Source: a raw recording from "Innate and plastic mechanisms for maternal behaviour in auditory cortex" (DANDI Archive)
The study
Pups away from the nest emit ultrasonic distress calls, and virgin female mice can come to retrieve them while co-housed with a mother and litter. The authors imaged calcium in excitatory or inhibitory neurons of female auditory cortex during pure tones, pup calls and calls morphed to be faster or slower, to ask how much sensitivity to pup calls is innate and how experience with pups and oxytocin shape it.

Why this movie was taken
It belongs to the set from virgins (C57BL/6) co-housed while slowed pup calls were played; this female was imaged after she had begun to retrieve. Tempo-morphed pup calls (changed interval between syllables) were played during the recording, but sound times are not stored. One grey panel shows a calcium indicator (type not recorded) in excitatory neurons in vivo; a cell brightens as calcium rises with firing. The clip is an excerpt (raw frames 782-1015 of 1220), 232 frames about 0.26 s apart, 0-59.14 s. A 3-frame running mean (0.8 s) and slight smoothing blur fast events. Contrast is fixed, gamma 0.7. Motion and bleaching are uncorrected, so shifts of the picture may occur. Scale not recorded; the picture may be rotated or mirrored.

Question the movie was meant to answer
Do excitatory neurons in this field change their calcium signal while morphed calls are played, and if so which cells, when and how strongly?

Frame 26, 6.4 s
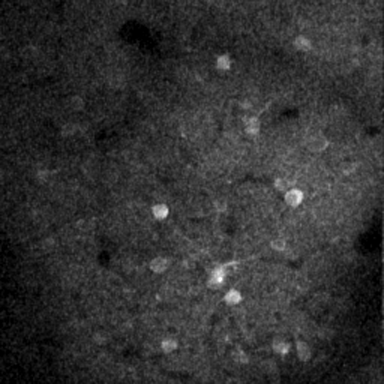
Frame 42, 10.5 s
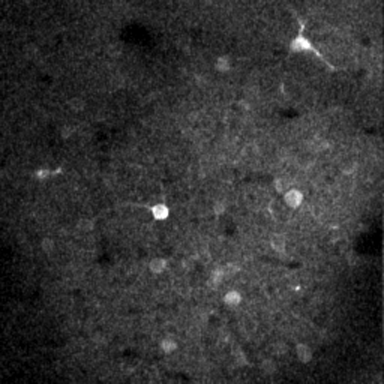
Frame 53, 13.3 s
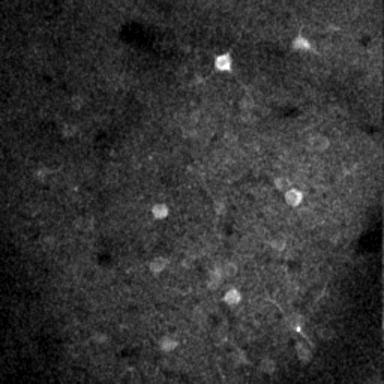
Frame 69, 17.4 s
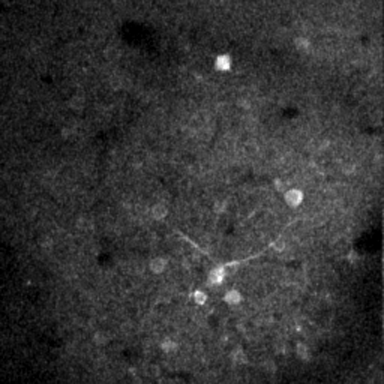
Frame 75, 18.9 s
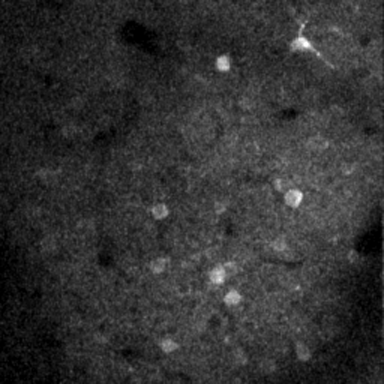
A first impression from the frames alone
The regular neuron may follow a three-cycle pattern: strong on every third burst, with a separate process lit only on the strong ones. Frames: the cell rises near 5.6, 15.4, 26.1, 36.4, 46.1 and 57.1 s. The third and sixth bursts are clearly the strongest, with a bright soma and a long dendrite. The other four are weak. The same short bright process beyond the steady soma is lit at 26.9 and 57.1 s and not in the sheets from the weak bursts. By the onset times in the notes, events three cycles apart are 30.7 to 31.0 s apart, a tighter spread than the 9.7 to 11.0 s between successive bursts. Inference: three stimuli, perhaps three tempos in fixed order, could give different size and delay, with the third driving both this cell and another. Caution: each position is seen only twice, and two strong bursts would share a position by chance about one time in five.

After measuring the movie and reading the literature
One neuron's response pattern repeats every three sounds
In two of two three-sound recordings of the same patch of a mouse's auditory cortex, one neuron's calcium responses repeated in the same three-step order, most simply because three pup calls were played in rotation and each evoked its own response, although the sound times are not stored.

Two limits come first. Sound times are missing, and only six of about thirty presentations are in the clip, so the decisive test cannot be run. The prediction that a four-sound recording of the same field should repeat every four cycles was run and failed.

What is seen: the neuron beside the small vessel gives six calcium transients on a 40-frame schedule. The third and sixth are largest (0.202, 0.241, 0.312, 0.153, 0.222, 0.432), as the first reader said. The four 'weak' bursts are not alike. Cycles 2 and 5 are early and brief; cycles 1 and 4 are later and long, like 3 and 6 but smaller. That makes two shapes and a size difference, each resting on two repeats. Cycles 1/4 and 3/6 are not separable by shape. The trace matches itself best at 120 frames (0.90, against 0.58 at 80 and 0.38 at 40), and the period-3 pairing is best of fifteen.

The process claim is not confirmed. The short process rises above nearby background on all six cycles, about twice as high on the strong ones. A second spot is only marginal on cycles 2 and 5. In another clip the process stays dark while the neuron responds, so it is probably another cell.

The independent check is the prototypical-call recording of the same field, also 1220 frames. The neuron responds twice and is silent once, in the same order both times, again best of fifteen. The other-mouse recording of that length shows no such order, nor do the remaining two. The claim therefore covers one neuron in one mouse and two recordings.

The record offers the simple cause: the session name lists three sounds, and 1220 frames fits thirty presentations. I infer three calls in rotation, each evoking its own response. Assigning the brief response to the short call is plausible but untested, and tempo cannot be separated from call identity.

Movement, splicing and whole-field light do not explain it. The 3-frame mean blurs timing but cannot create a 120-frame repeat. Chance order remains a rival at about one in ten.

Neurons that respond differently to different calls or intervals are expected. The nearest paper I opened reports interval-dependent responses in cat auditory cortex (PMC2679037); what is left is one further example with pup calls. The source paper could not be opened. The practical value is a hint that sound order may be recoverable in some unlabelled files.

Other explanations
1. Chance order of trial-to-trial variation: for it, two repeats per position, the failed four-cycle test and no effect in rec_15981163; against it, rank 1/15 in both 1220-frame clips, more first-rank spots than chance (18 vs 7.1; 12 vs 3.3), and a silent position recurring. About 0.10.
2. One sound with intrinsic slow rhythm or adaptation: for it, no sound log; against it, three named sounds, onsets locked to 40 frames, different latencies. About 0.03.
3. Movement, focus, light, averaging or excerpting: residual shifts at most 1.3 px, no spliced frames. Global median changes (0.0028, -0.0034, -0.0028, -0.0017, -0.0015, 0.0035) exceed frame noise (0.0007) but are about a hundredfold smaller than the soma signal and do not follow the cycle. The 3-frame mean blurs timing by 0.26 s either side, less than the 0.5-0.8 s latency gap, and cannot create a 120-frame repeat. About 0.02.
4. The process is part of N: for it, correlation 0.74 here; against it, 0.42 and 0.38 in the other two clips, and in rec_15981125 cycles 2 and 4 N rises 0.114 and 0.212 while process A stays at 0.020 and 0.031. A separate cell or fibre is about 0.75 likely; A and B (0.65-0.88) may be one fibre.

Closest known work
Nearest opened: PMC2679037 (passages). Same: auditory-cortex neurons respond differently in time to sound trains of different interval. Differs: spikes, clicks, cat. Left as new: only one more example, with pup calls, in one mouse neuron by calcium imaging.
PMC7677212 (source; tried, not openable): the same recordings and question.
PMC13321355 (passages): pup-call responses across the brain after experience; no tempo morphs or single-cell time courses in the passages seen.
PMC8387235 (passages): same co-housing model, tetrode and photometry call responses; no morph tuning in the passages seen.
PMC5830453 (abstract opening only): sparse, heterogeneous responses to ultrasonic calls.
PMC8645005 (abstract opening only): call-selective neurons in marmoset.

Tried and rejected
'Process only on strong bursts': rejected. Three distinct shapes: narrowed to two shapes plus a size difference. Joint probability of 1/225 from an earlier draft: dropped, because the first clip suggested the hypothesis. Four-cycle prediction in the 1620-frame clip: failed. Field-wide search in this clip: 3% of 318 spots have r above 0.5 at 120 frames, though 18 of 107 bright ones rank first. Other mice: nothing clear. Crude deconvolution suggests one short event in cycles 2/5 and drawn-out activity in the others, with an assumed decay time.

